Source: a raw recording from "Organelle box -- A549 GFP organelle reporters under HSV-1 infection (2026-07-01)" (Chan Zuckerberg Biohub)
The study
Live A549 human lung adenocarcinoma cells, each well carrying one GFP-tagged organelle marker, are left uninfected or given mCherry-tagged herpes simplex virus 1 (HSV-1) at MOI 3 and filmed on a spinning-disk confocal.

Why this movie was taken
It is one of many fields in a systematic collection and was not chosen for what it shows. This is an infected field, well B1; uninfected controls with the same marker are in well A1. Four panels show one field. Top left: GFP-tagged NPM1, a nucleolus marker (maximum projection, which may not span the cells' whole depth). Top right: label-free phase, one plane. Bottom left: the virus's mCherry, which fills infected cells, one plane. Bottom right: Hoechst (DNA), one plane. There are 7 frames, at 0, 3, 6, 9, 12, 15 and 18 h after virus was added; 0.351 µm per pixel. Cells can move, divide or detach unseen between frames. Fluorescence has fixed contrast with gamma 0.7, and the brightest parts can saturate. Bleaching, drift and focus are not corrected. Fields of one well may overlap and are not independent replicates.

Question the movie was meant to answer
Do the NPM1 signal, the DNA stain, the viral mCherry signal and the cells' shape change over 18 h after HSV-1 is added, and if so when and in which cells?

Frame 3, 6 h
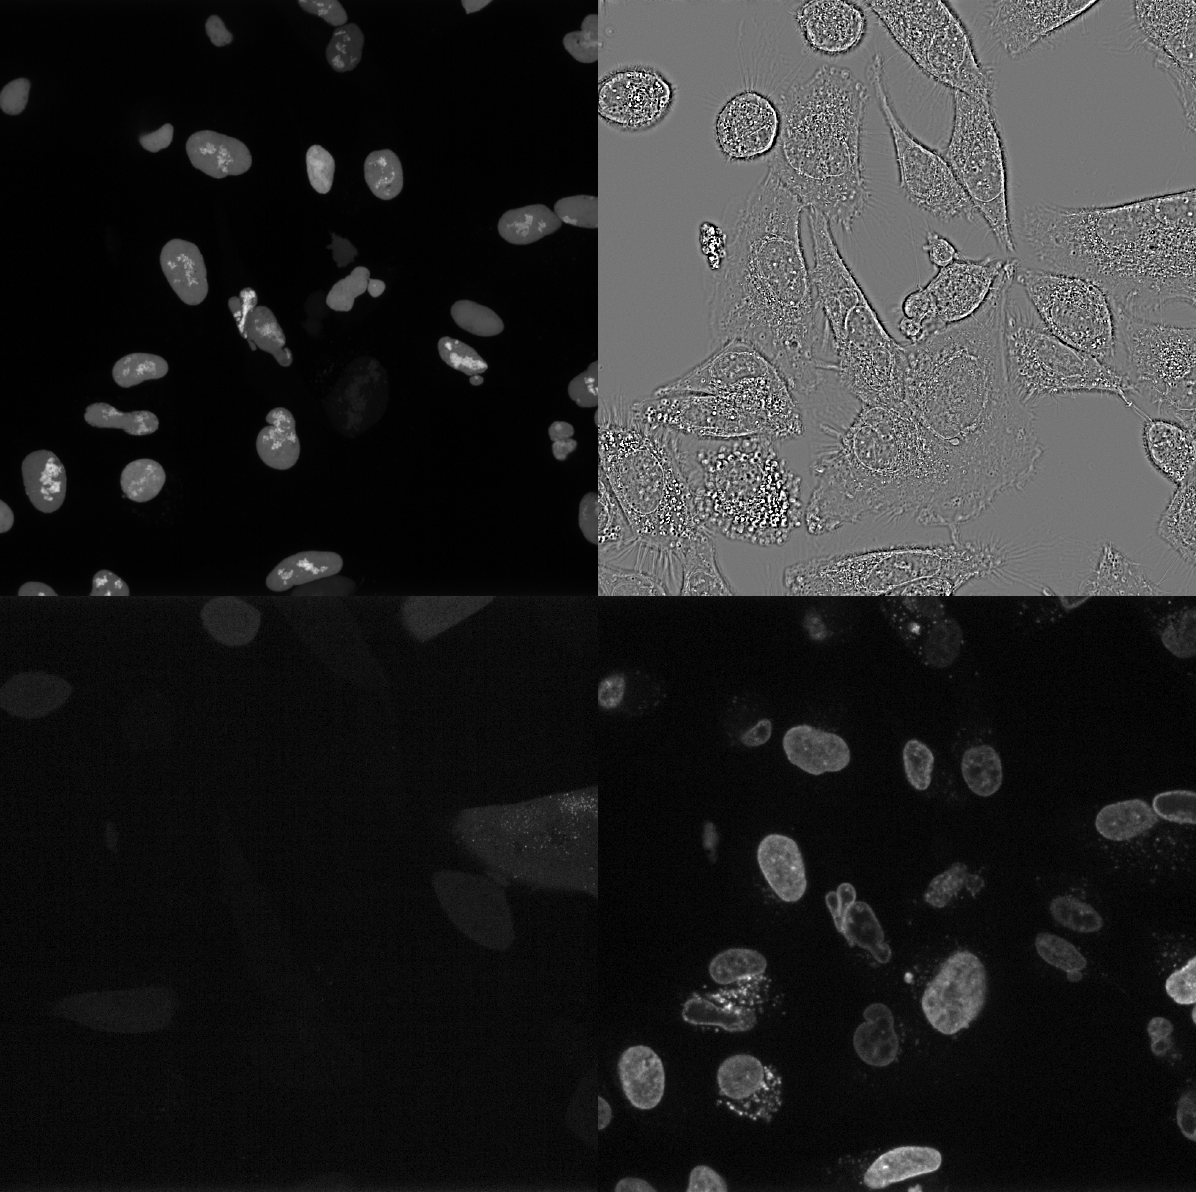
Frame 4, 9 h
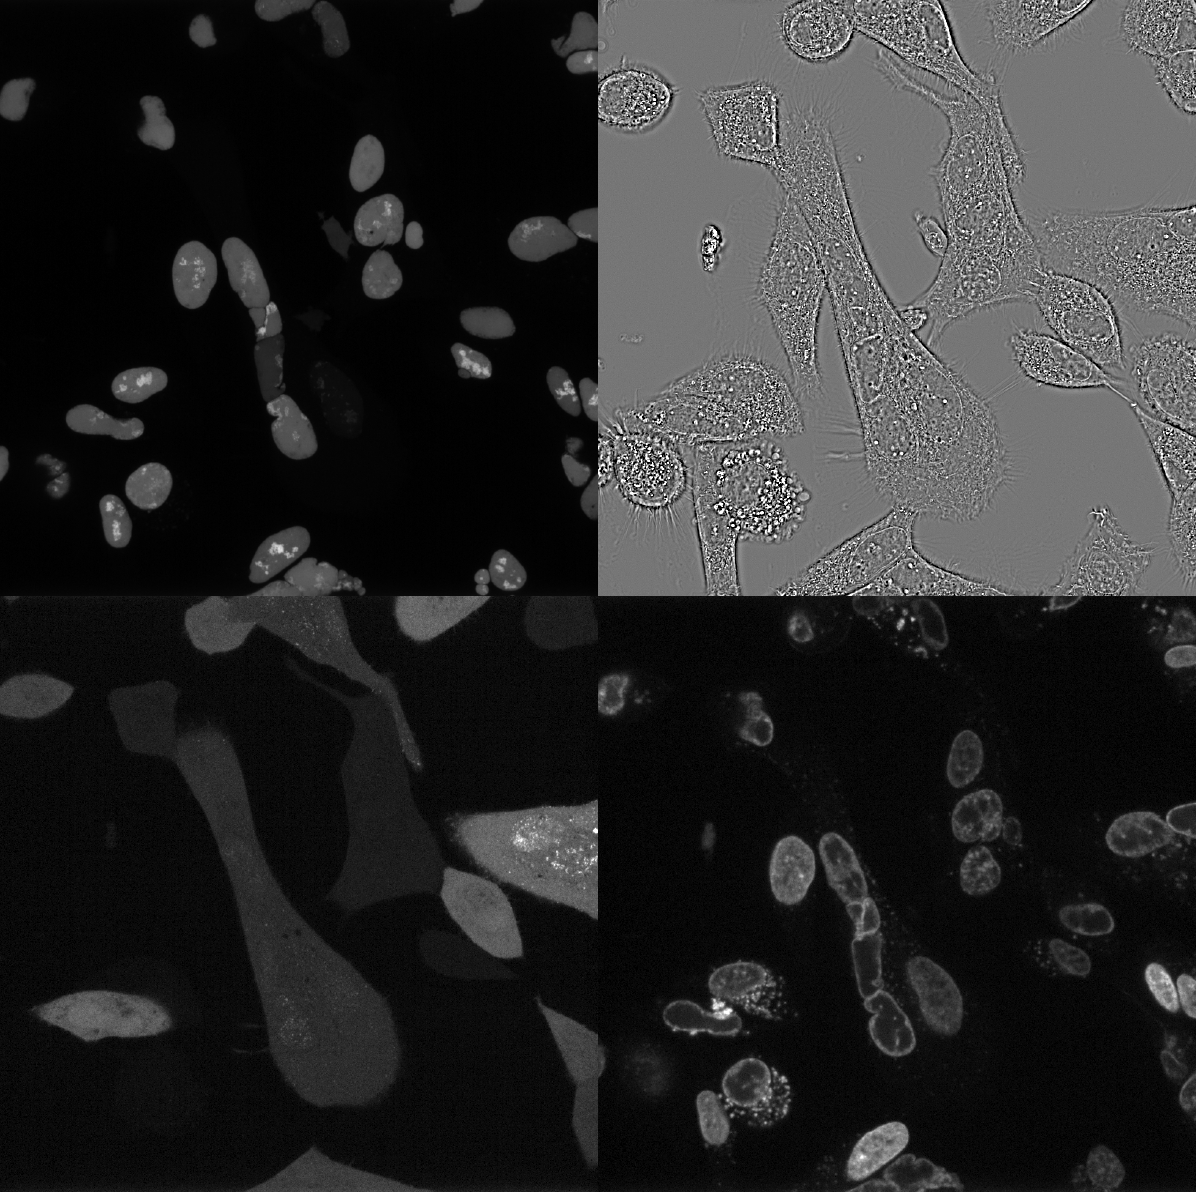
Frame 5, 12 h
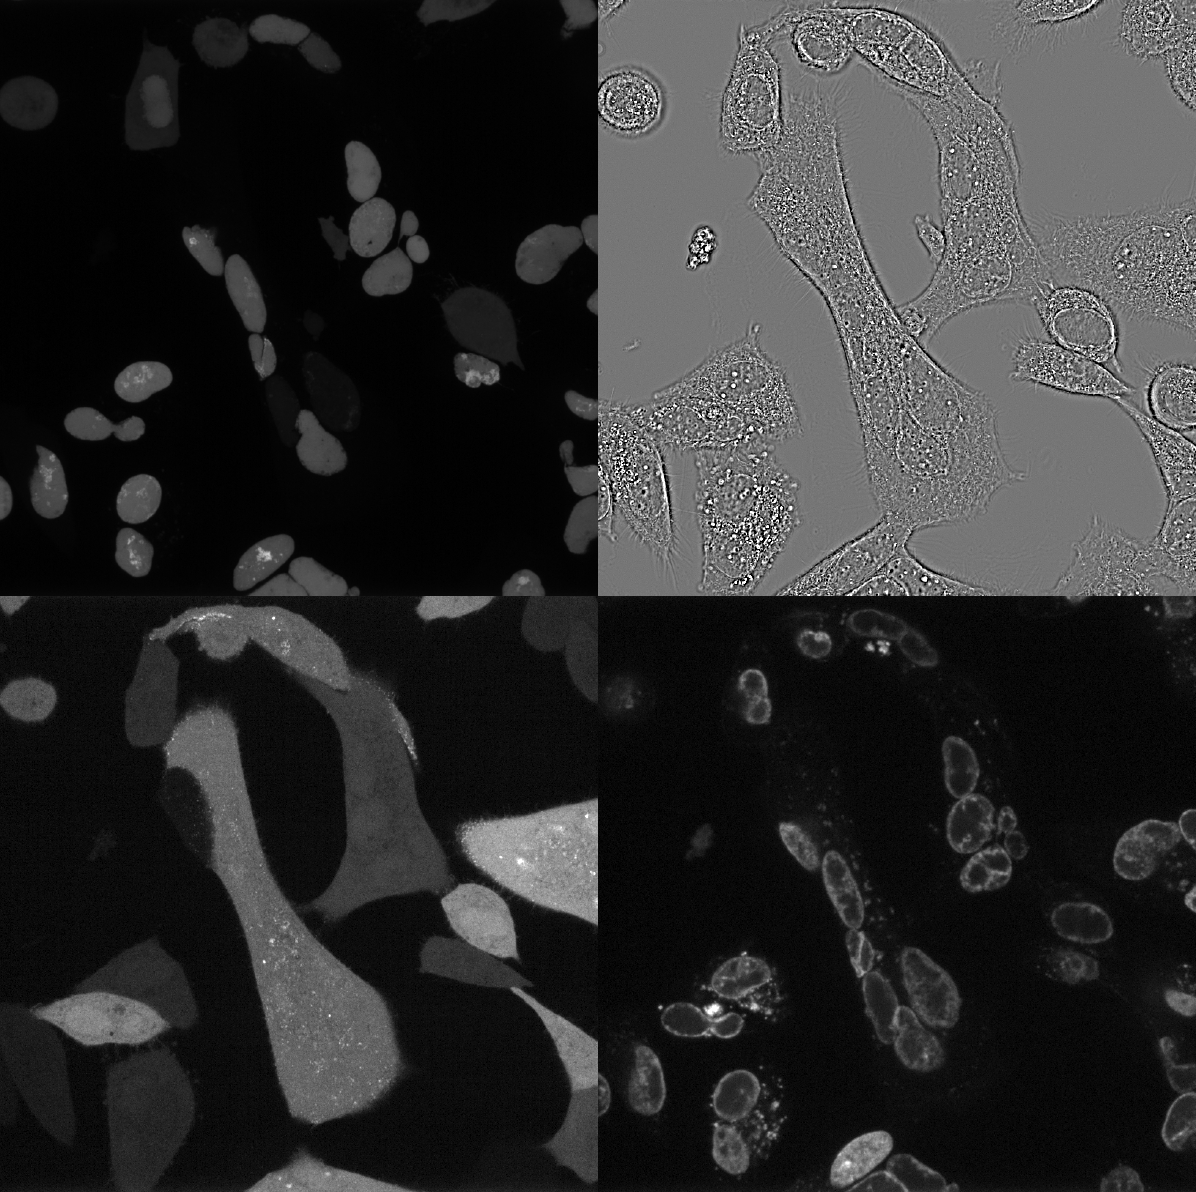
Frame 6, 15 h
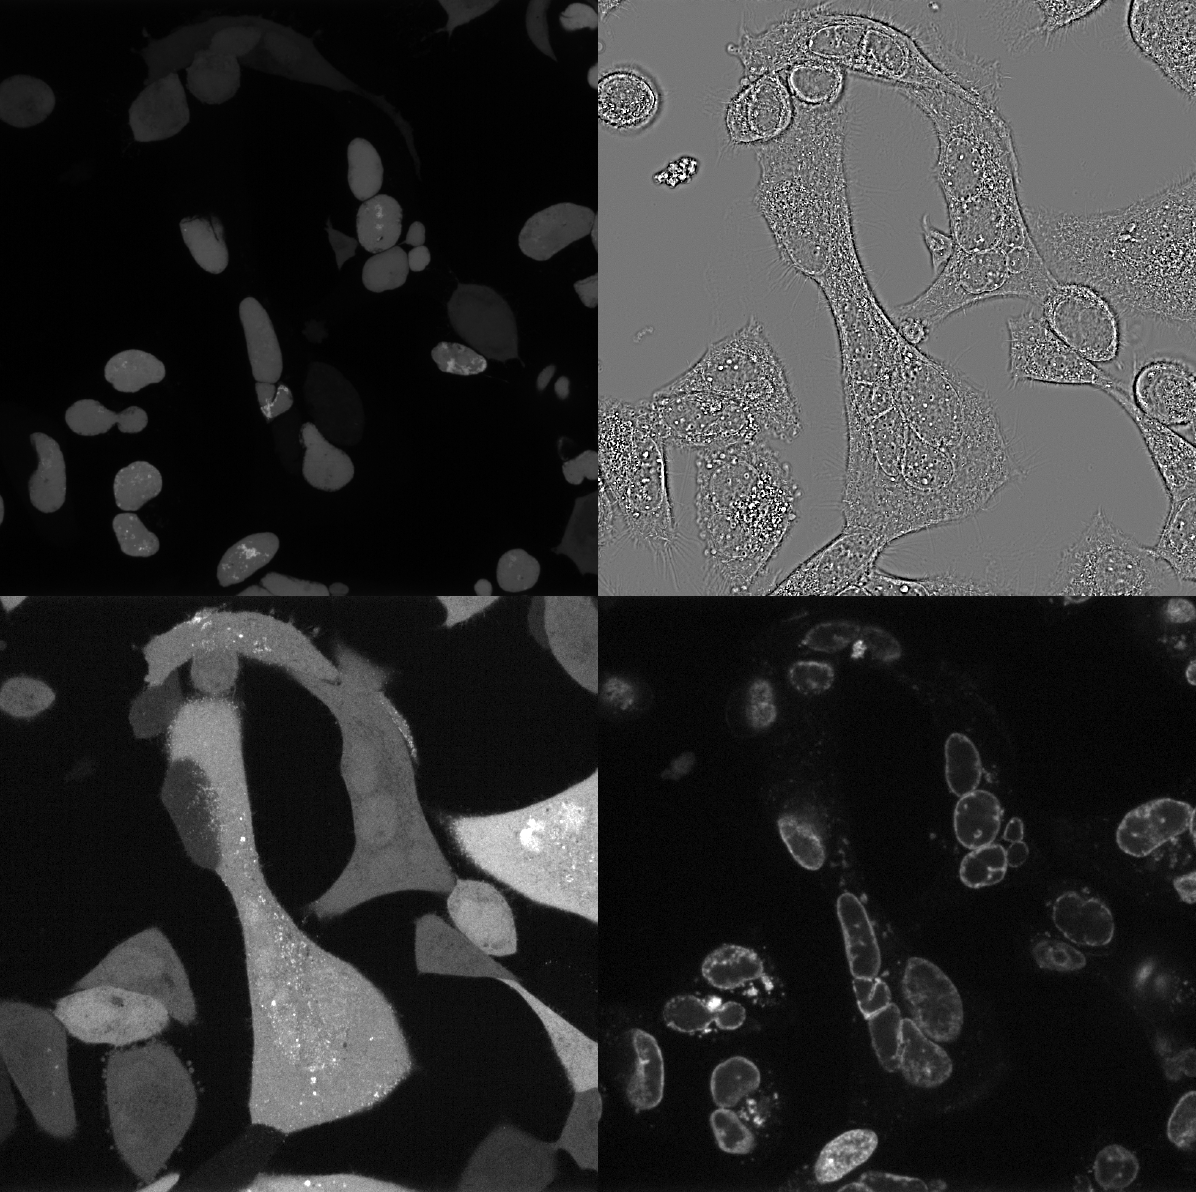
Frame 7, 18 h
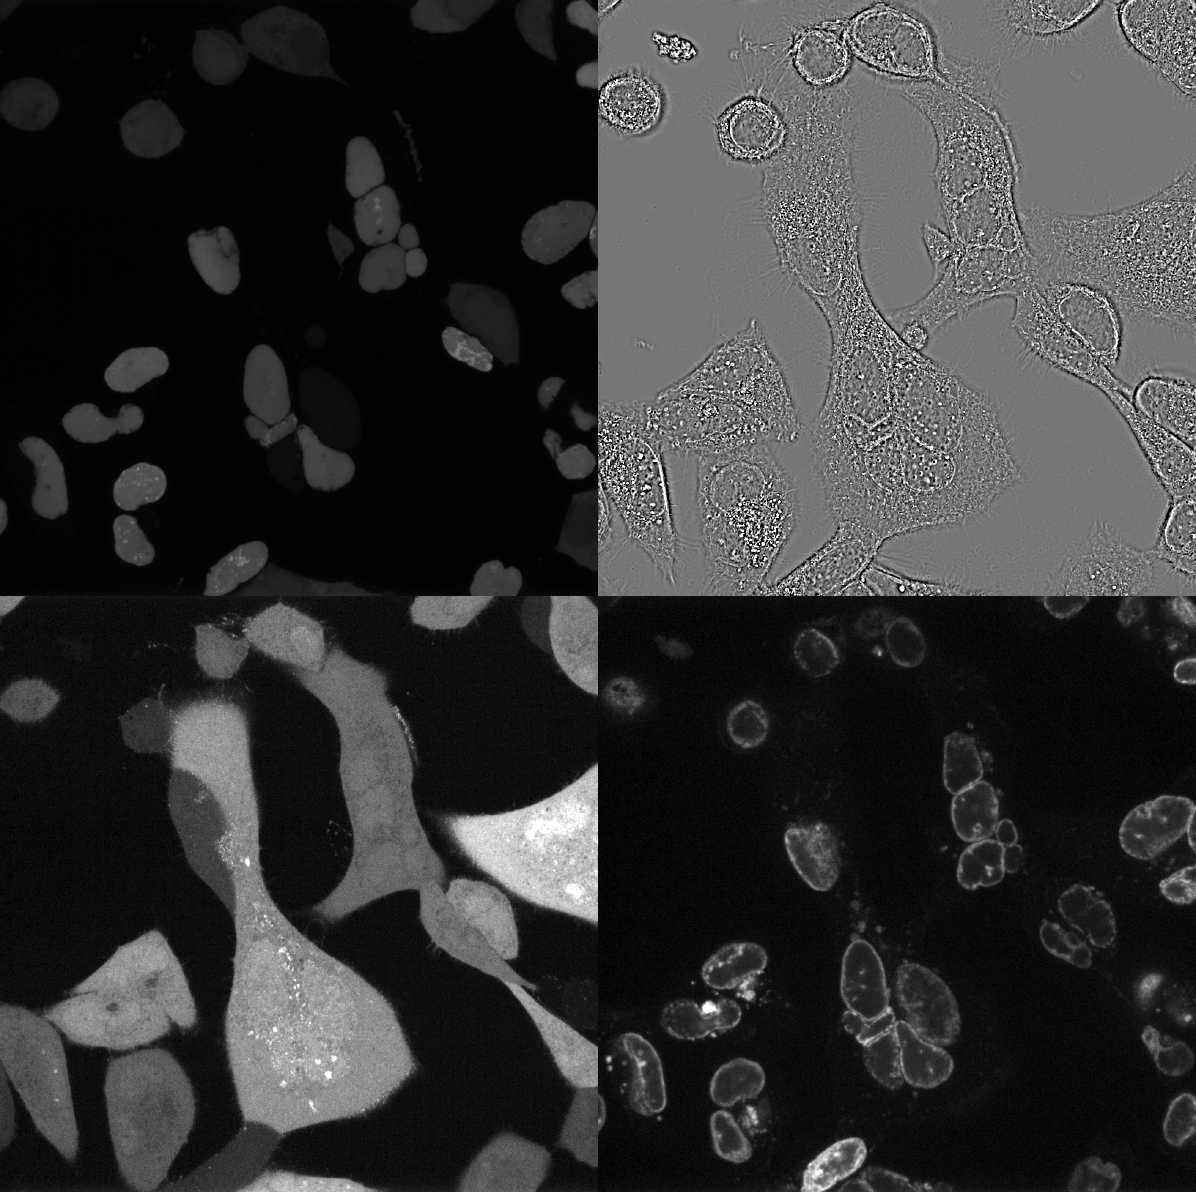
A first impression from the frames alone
One nucleus in a shared cytoplasm empties of NPM1-GFP while its sister nuclei keep theirs. Frames: after apparent fusion, one row nucleus falls about sevenfold in GFP from 9 to 15 h, according to the notes, reaching the level of the huge nucleus. The other nuclei lose only about 10-40%. Hoechst still outlines the emptied nucleus. Known: NPM1 shuttles between nucleus and cytoplasm, and nuclei in a heterokaryon normally exchange shuttling proteins. Inference: nuclear retention fails one nucleus at a time, through a local envelope or pore defect, export, or loss of binding sites, not through a state set by the whole cytoplasm. The neighbours in the same cytoplasm act as an internal control against bleaching, GFP dilution and cell-wide degradation.

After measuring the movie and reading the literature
One nucleus loses nucleolar protein, its cellmates don't
In one giant cell formed by fusion during herpes simplex infection, one nucleus lost nearly all of a GFP-tagged nucleolar protein over several hours while three other measured nuclei in the same cytoplasm kept most of theirs; why is not known.

No test of cause could be run: there is no raw z-stack, inert nuclear reporter or envelope marker. What follows is one firm case.

HSV-1 fuses some of these A549 cells. In the main field a shared cell appears between 6 and 9 h, with a row of NPM1-GFP-rich nuclei and one huge nucleus that was NPM1-poor from the start. The infection mCherry is continuous across it from 9 h on, while a touching unfused cell differs sharply.

One of five tracked nuclei empties. At 6 h it is bright, with a nucleolus and a small bleb. With display gamma inverted, its nucleoplasmic GFP is about 135-170 at 6 h, 66 at 9 h, 17.5 at 12 h, 8.4 at 15 h and 12.7 at 18 h, level with the huge nucleus. Three measured sisters fall 17-41% between 9 and 15 h, about as the field does or somewhat more. Hoechst does not fall. The loss began before 9 h, possibly before fusion, so the sisters control only the later part. The other shared cell in this field keeps its large nuclei bright.

The GFP is a projection, which can hide a nucleus: a bright nucleus in rounded B_1_14 reads 19 at 15 h and 106 at 18 h. Here an even plateau, focused DNA and phase outlines, and bright touching neighbours over 9-18 h make that unlikely. Identity at 6-9 h rests on row order, bleb and weak Hoechst; the other nearby dim nucleus was accounted for.

Of three other infected movies, one (B_1_14) has a possible case, but that nucleus was already dimmer at 6 h, before visible mCherry. Two uninfected controls showed none but lack fused cells.

A local barrier or retention failure is the best inference. HSV-1 can dilate pores and impair the envelope, and blebbed nuclei can rupture. Against an open rupture, the nucleus stays about fivefold above cytosol, the loss takes hours, and neither cytosol nor sisters visibly gain. Two sisters are also lobed or knobbed, so the bleb is not distinctive. Degradation confined to the nucleus remains possible; the sisters argue only against bleaching and uniform cell-wide loss.

The first reader expected NPM1 to equalise between nuclei. The huge nucleus gains nothing visible in nine hours, so net exchange looks low in this cell, or its import is impaired.

NPM1 leaving nucleoli in HSV-1 infection is known. One nucleus emptying beside retaining cellmates was not found in ten searches. It is a credible lead, with mechanism and frequency untested.

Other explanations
1) Loss confined to the nucleus by degradation or lower NPM1 stability, for example from unequal infection stage: about 25%. For: no cytosolic gain, slow decay; T lay in a cell without detectable mCherry at 6 h (9.8) while A, R and B lay at 12.7-14.2, so histories differ. Against: A and B share R's early mCherry yet keep GFP. Not testable here. 2) Wrong nucleus linked at 6-9 h: about 10%; 3 h gaps, T moved about 40 µm. Against: row order, bleb, Hoechst, and R's further fall at 9-15 h, when linkage is easy. 3) Nucleus outside the projected depth: about 5-8%. The projection can do this (B_1_14 partner at 15 h). Against in R: even plateau, Hoechst and phase outline in focus, bright touching neighbours, persistence over 9-18 h in a flat cell. 4) Separate unfused cell: about 5%; mCherry is one plane. 5) Bleaching, saturation or display: under 2%.

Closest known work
Nearest: PMC6584977 (opened, passages): HSV-1 infection dilates nuclear pores and impairs the envelope, aided by viral Us3, with nuclear material protruding. Same: virus and a plausible route. Differs: electron microscopy of fixed cells, no NPM1, and no comparison of nuclei in one cytoplasm in the passages read. Left as new: live view of one nucleus emptying while cellmates do not, n = 1 firm. PMC3019417 (opened) and PMC10535440 (opened): HSV-1 UL24 redistributes B23/NPM1 from nucleoli; same protein and virus, not loss from one nucleus. PMC13761373 (opened, passages): blebbed nuclei rupture repeatedly, NLS-GFP; uninfected MEFs. PMC5676043 (opened): live tagged proteins in HSV-1 infection; no text match for NPM1 or syncytia. PMC6095493 (abstract only): histone H1 exchanges between Aspergillus nuclei; a contrast.

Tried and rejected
Automatic search for neighbouring nuclei with over 4-fold GFP difference at equal mCherry: missed the known case in the main movie, so its negatives are not used; its hits at other sites were mostly border, mitotic, debris or GFP-poor cells, including in controls. Dim-nucleus search found the B_1_14 cell; candidates in B_1_10 and B_1_13 were viewed and rejected as rounded, dying or separate cells. Sister integrated GFP (1,523k, 955k, 714k, 747k, 658k at 6-18 h) shows no gain, but thresholding merged R with neighbours at 6 h and missed pieces at 9 and 15 h, so it is no mass balance. mCherry cannot test leakiness: it fills every nucleus (R 460, cytosol 407 at 15 h).

